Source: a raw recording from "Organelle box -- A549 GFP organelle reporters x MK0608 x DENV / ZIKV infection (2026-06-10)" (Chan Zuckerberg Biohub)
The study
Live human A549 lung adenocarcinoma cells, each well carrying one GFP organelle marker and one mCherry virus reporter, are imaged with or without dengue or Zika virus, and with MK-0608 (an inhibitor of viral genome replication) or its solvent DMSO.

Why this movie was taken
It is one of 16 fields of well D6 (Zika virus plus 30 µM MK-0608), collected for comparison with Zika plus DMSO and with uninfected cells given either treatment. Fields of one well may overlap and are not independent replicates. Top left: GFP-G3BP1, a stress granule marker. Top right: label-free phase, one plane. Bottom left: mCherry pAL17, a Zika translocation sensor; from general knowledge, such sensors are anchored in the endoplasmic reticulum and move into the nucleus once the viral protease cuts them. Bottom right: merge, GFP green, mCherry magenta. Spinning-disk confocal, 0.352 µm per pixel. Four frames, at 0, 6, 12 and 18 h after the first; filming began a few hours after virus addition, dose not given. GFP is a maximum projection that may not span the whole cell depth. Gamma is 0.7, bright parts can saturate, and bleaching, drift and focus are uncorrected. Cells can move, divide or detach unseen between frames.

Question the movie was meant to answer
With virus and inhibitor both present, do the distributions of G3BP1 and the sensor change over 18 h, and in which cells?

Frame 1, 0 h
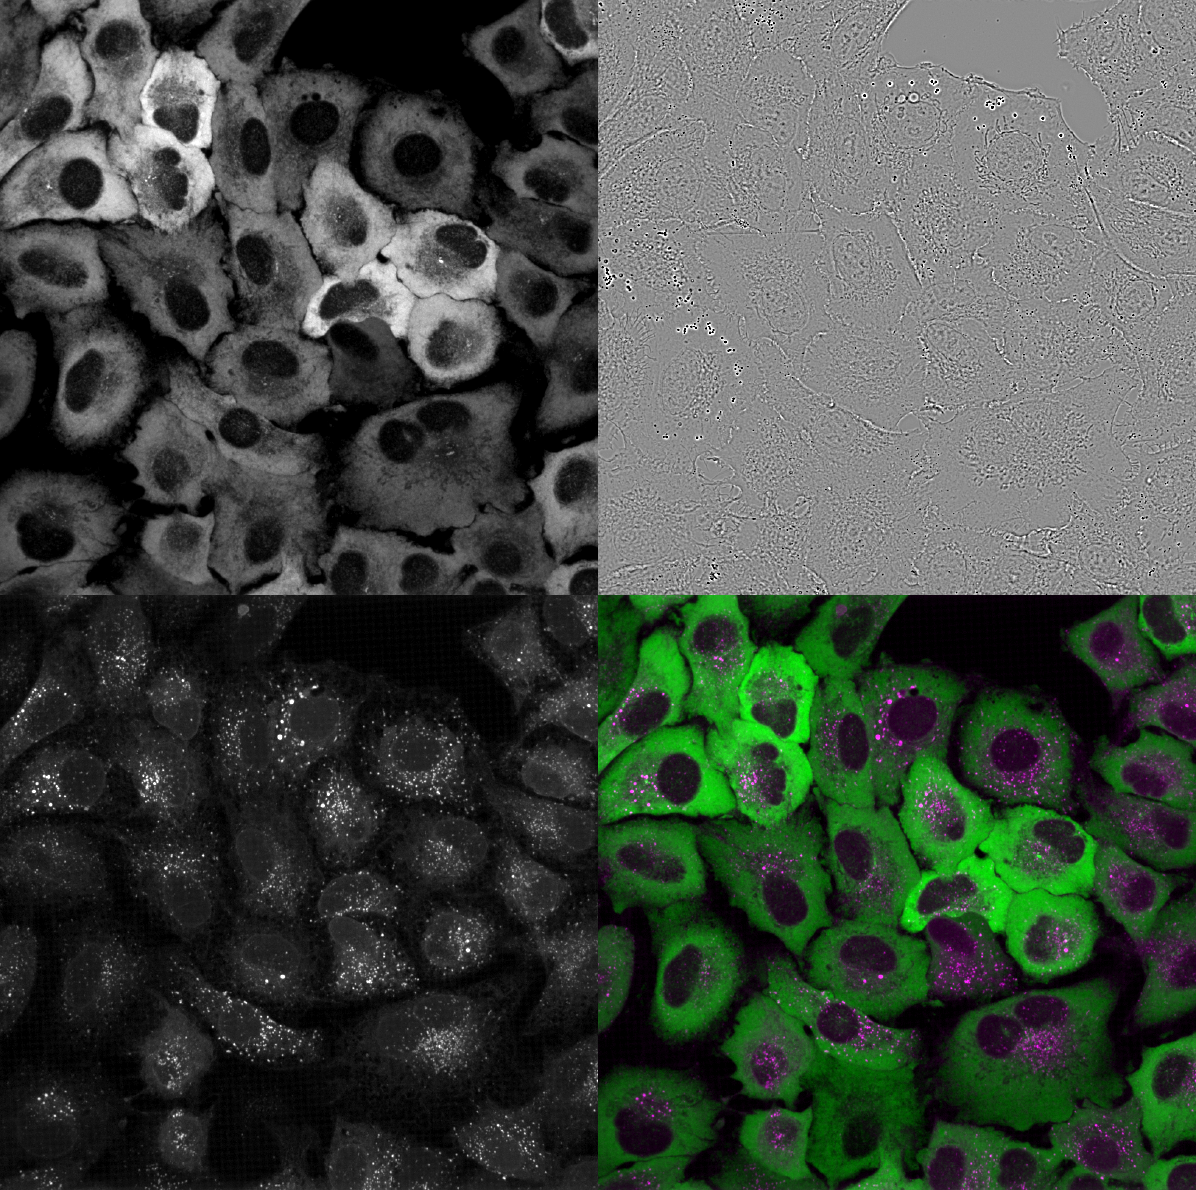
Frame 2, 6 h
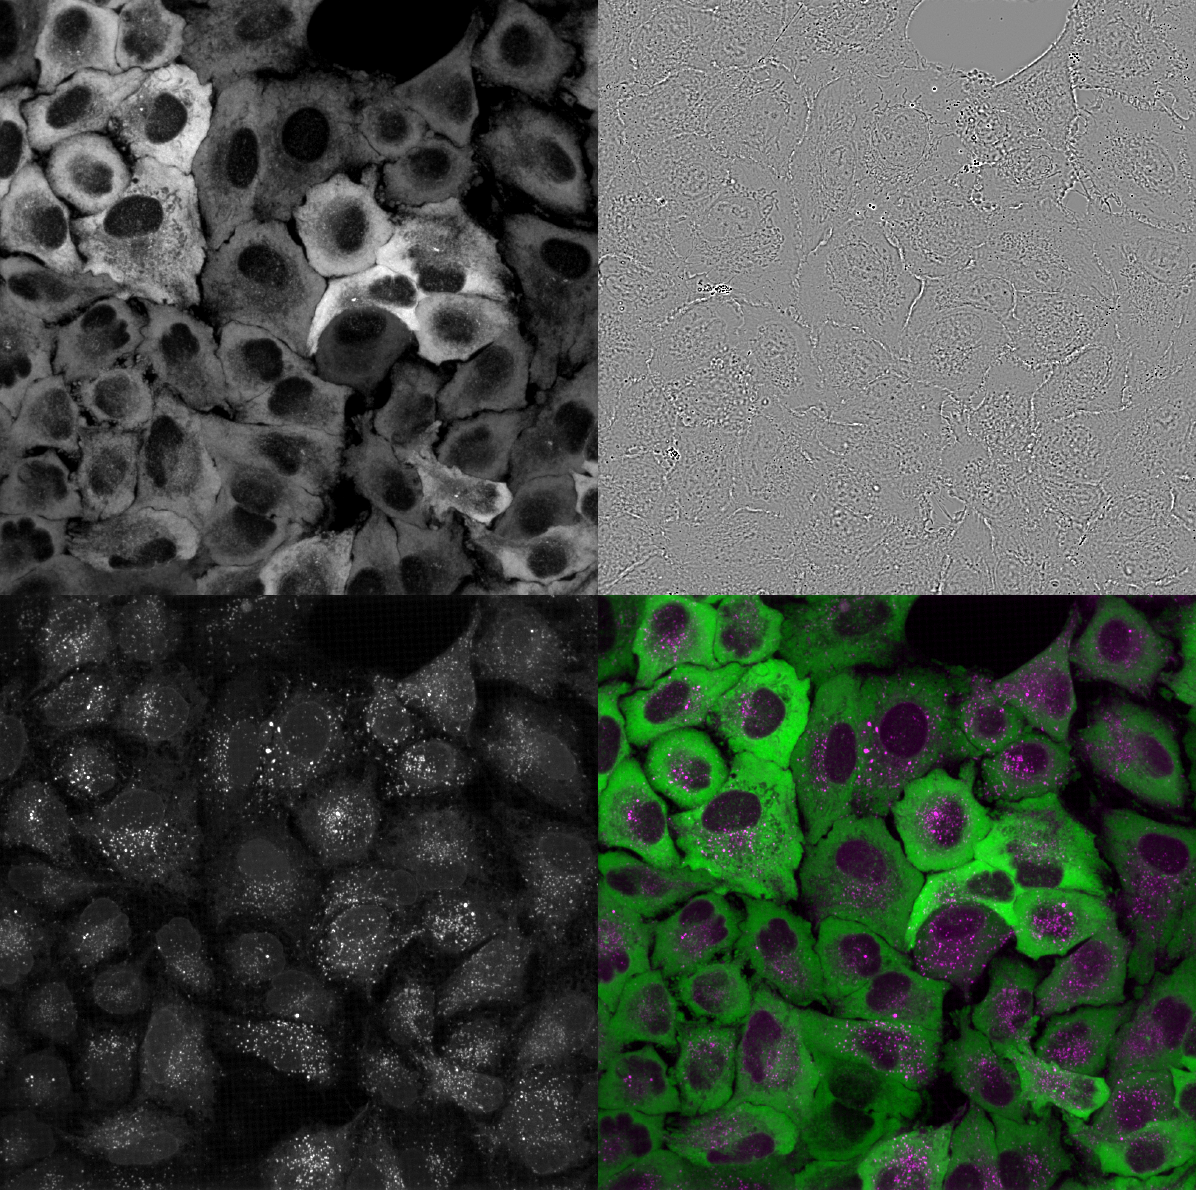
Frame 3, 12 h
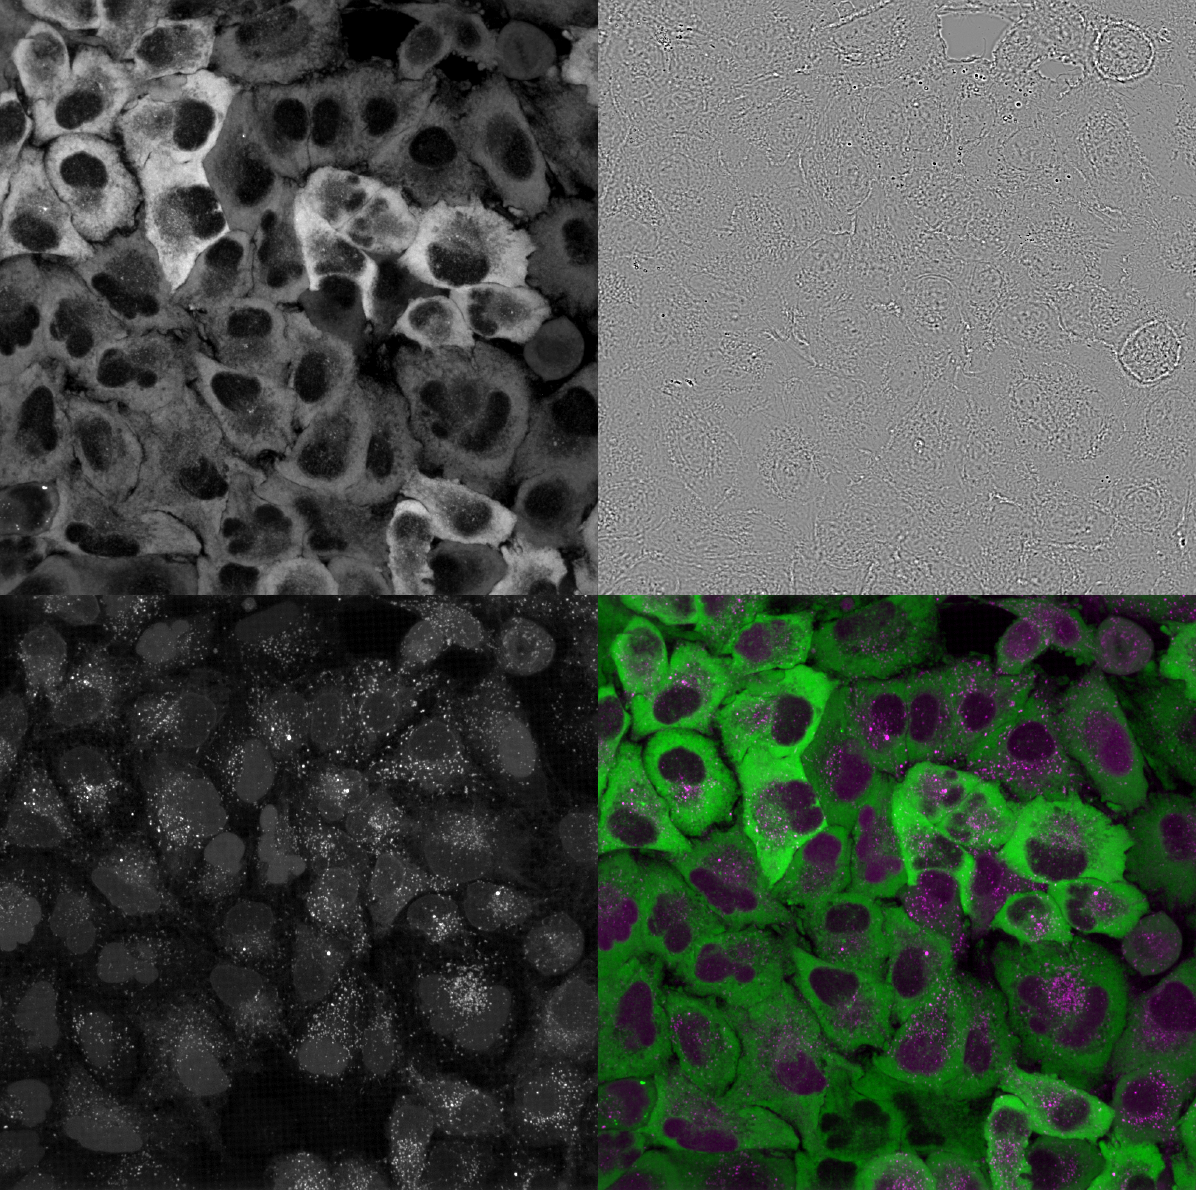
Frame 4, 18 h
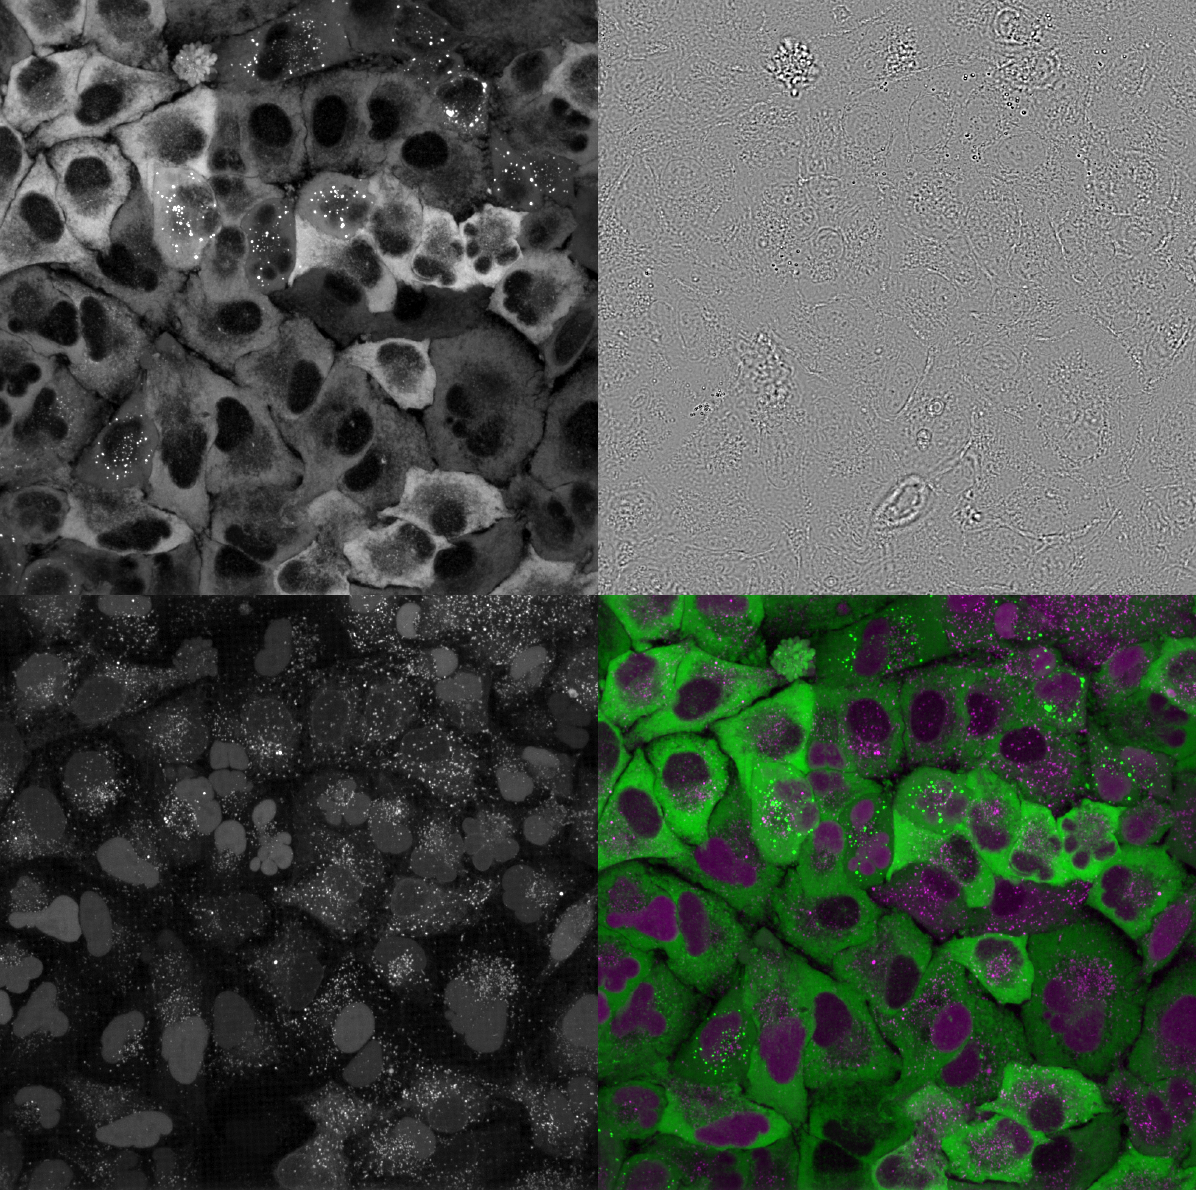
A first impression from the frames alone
Protease reporter and G3BP1 response are uncoupled: the strongest sensor release is not where the foci are. Seen: focus-bearing cells that can be matched have mCherry in the nucleus, yet some of the most evenly filled nuclei lie in cells with dispersed G3BP1, and foci are concentrated elsewhere. Established: the sensor reports viral protease, whereas PKR and RNase L respond to double-stranded RNA. Inference: the two readouts may follow different viral products, with the inhibitor allowing translation of protease while keeping double-stranded RNA low in most cells. High viral protein might also actively suppress granules, as flaviviruses are known to do. Sensor expression differs between cells, so brightness is not a direct measure of protease.

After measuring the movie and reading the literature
G3BP1 granules favour sensor-bright cells in one field
In this field of Zika-infected cells given a replication inhibitor, 8 of 10 cells with G3BP1 granules had an infection sensor clearly bright in the nucleus, against 15 of 52 cells without granules, so the granules are not away from the strongest sensor signal as first proposed.

No viral RNA, protease protein or translation was measured, cells were not followed between frames, and the comparison was not adjusted for reporter expression. So mechanism is untested throughout.

The sensor enters the nucleus when viral protease cuts it; G3BP1 condenses when a cell mounts a stress or RNA-sensing response. The first reader proposed that the two part company at 18 h. I measured 62 nuclei and assigned foci to cells.

Half of the observation stands: 15 of 23 sensor-positive cells have no foci. The titled half does not. Eight of 10 focus cells, against 15 of 52 others, exceed the uninfected limit; the two brightest nuclei and five of the top ten belong to focus cells (AUC 0.82-0.84). Automatic foci counts agree. Only one focus cell lies lower left, but nuclei there are not significantly brighter (p=0.79). Crops show bright nuclei in upper-right focus cells beside dim nuclei in smooth cells.

This association is firm in one field only. Two more drug fields lean the same way with eight focus cells, not significantly; 5 of 18 drug-well focus cells are not sensor-positive, one with no visible sensor. In two DMSO fields nuclear brightness does not predict foci, and the nuclear-to-cytoplasmic ratio does so no better than GFP level. Within the main field's focus cells, more foci tend to go with less sensor (p=0.09). Suppression of granules at high viral load, known for arsenite stress, therefore remains possible but is not shown.

Sensor release climbs from 7% to 56% of measured nuclei over 18 h while foci jump in the last frame; in two DMSO fields both rise earlier. The uninfected field stays at 0-5%, its last frame by construction because it sets the limit. My preferred inference, about 60%, is that foci come later than release and in a subset. Foci per sensor-positive cell are rarer with drug (13 of 51) than without (23 of 57), as the reader's idea would allow, but an earlier infection stage explains this equally.

Could the data handling produce it? GFP is a maximum projection, so foci of an overlying cell can be assigned to a nucleus below, and thin or out-of-range foci may be missed; this could blur the relation or mislabel single cells. The mCherry projection is not stated. Gamma was inverted; few nuclei pixels clip. Four frames cannot show foci that come and go.

Nearest opened paper: PMC5531678. Dengue-infected A549 cells also vary in RNase L activation. The record is silent. As titled the finding is not real; what remains, that only some sensor-positive cells show granules, is ordinary.

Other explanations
1. Uncoupling with protease made while dsRNA stays low under the drug: about 10%. For: 15 of 23 sensor-positive cells lack foci here; overall 38 of 51 in three drug fields, against 34 of 57 in two DMSO fields (sums of), so foci are indeed somewhat rarer per sensor-positive cell with drug. Against: association is positive in the main field and brightness is no better a predictor without drug. dsRNA unmeasured; one well per condition; the difference may only reflect a later infection stage in DMSO.
2. Granule suppression in cells with much viral protein: about 10% as main cause. For: Zika blocks arsenite granules (PMC5531678); among sensor-positive DMSO cells AUC 0.37 and 0.39; within main focus cells rho -0.56. Against: none significant (p=0.26, 0.33, 0.09).
3. Sensor expression differences: contribute. One D6_5 focus cell has no visible sensor, and brightness and N/C disagree in DMSO.
4. GFP-G3BP1 expression: not excluded. Focus cells have more GFP (D6 pooled rank 0.64, p=0.04; DMSO 0.63, p=0.003; D6 without main 0.68, equal to the sensor's 0.68). Sensor is the better predictor only in the main field. Foci themselves may raise the GFP value.
5. Foci dissolving or appearing between frames: untestable at 6 h steps.

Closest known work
Nearest opened: PMC5531678 (passages): Zika in Vero and U2OS GFP-G3BP1 cells, granules scored per infected cell; 0% in unstressed infected cells, arsenite granules 21.6% vs 81.4% in mock. Same: virus, granule marker, per-cell scoring. Differs: no inhibitor, protease sensor or A549; here unstressed infected A549 do show foci. Left as new: only a per-cell comparison with a protease sensor under MK-0608, too small to count as a finding.
PMC6613768 (passages): about 20% of Zika-infected cells show arsenite granules; similar heterogeneity, Huh7, fixed.
PMC8177694 (passages): dengue in A549; most, not all, infected cells activate RNase L with little difference in viral mRNA. Differs: dengue, no G3BP1 foci in the passages read, no inhibitor.
PMC9640912 (passages): ER-anchored flavivirus protease reporter entering the nucleus from about 8 h; same sensor principle, no stress granules found by search.
PMC8857493 (passages): VCP-NPL4 granule disassembly, Japanese encephalitis virus.
PMC13497286 (passages): stage-dependent granules in alphavirus and coronavirus infection.
PMC7008361, PMC11236161: not opened, abstracts only.

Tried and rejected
Automatic nuclear segmentation missed or invented nuclei; used only for the control limit and time-course fractions. First foci detector fired on cell edges; replaced by a ring-contrast detector, which still gives 102-165 background peaks in uninfected cells. Lower-left brightness: no difference. Inverse relation among sensor-positive cells: not significant in any field. Cell tracking not attempted: cells shift too far between frames. Not run: partial correlation for GFP or sensor expression, blinded labelling, the false-positive rate of focus calls per uninfected cell.

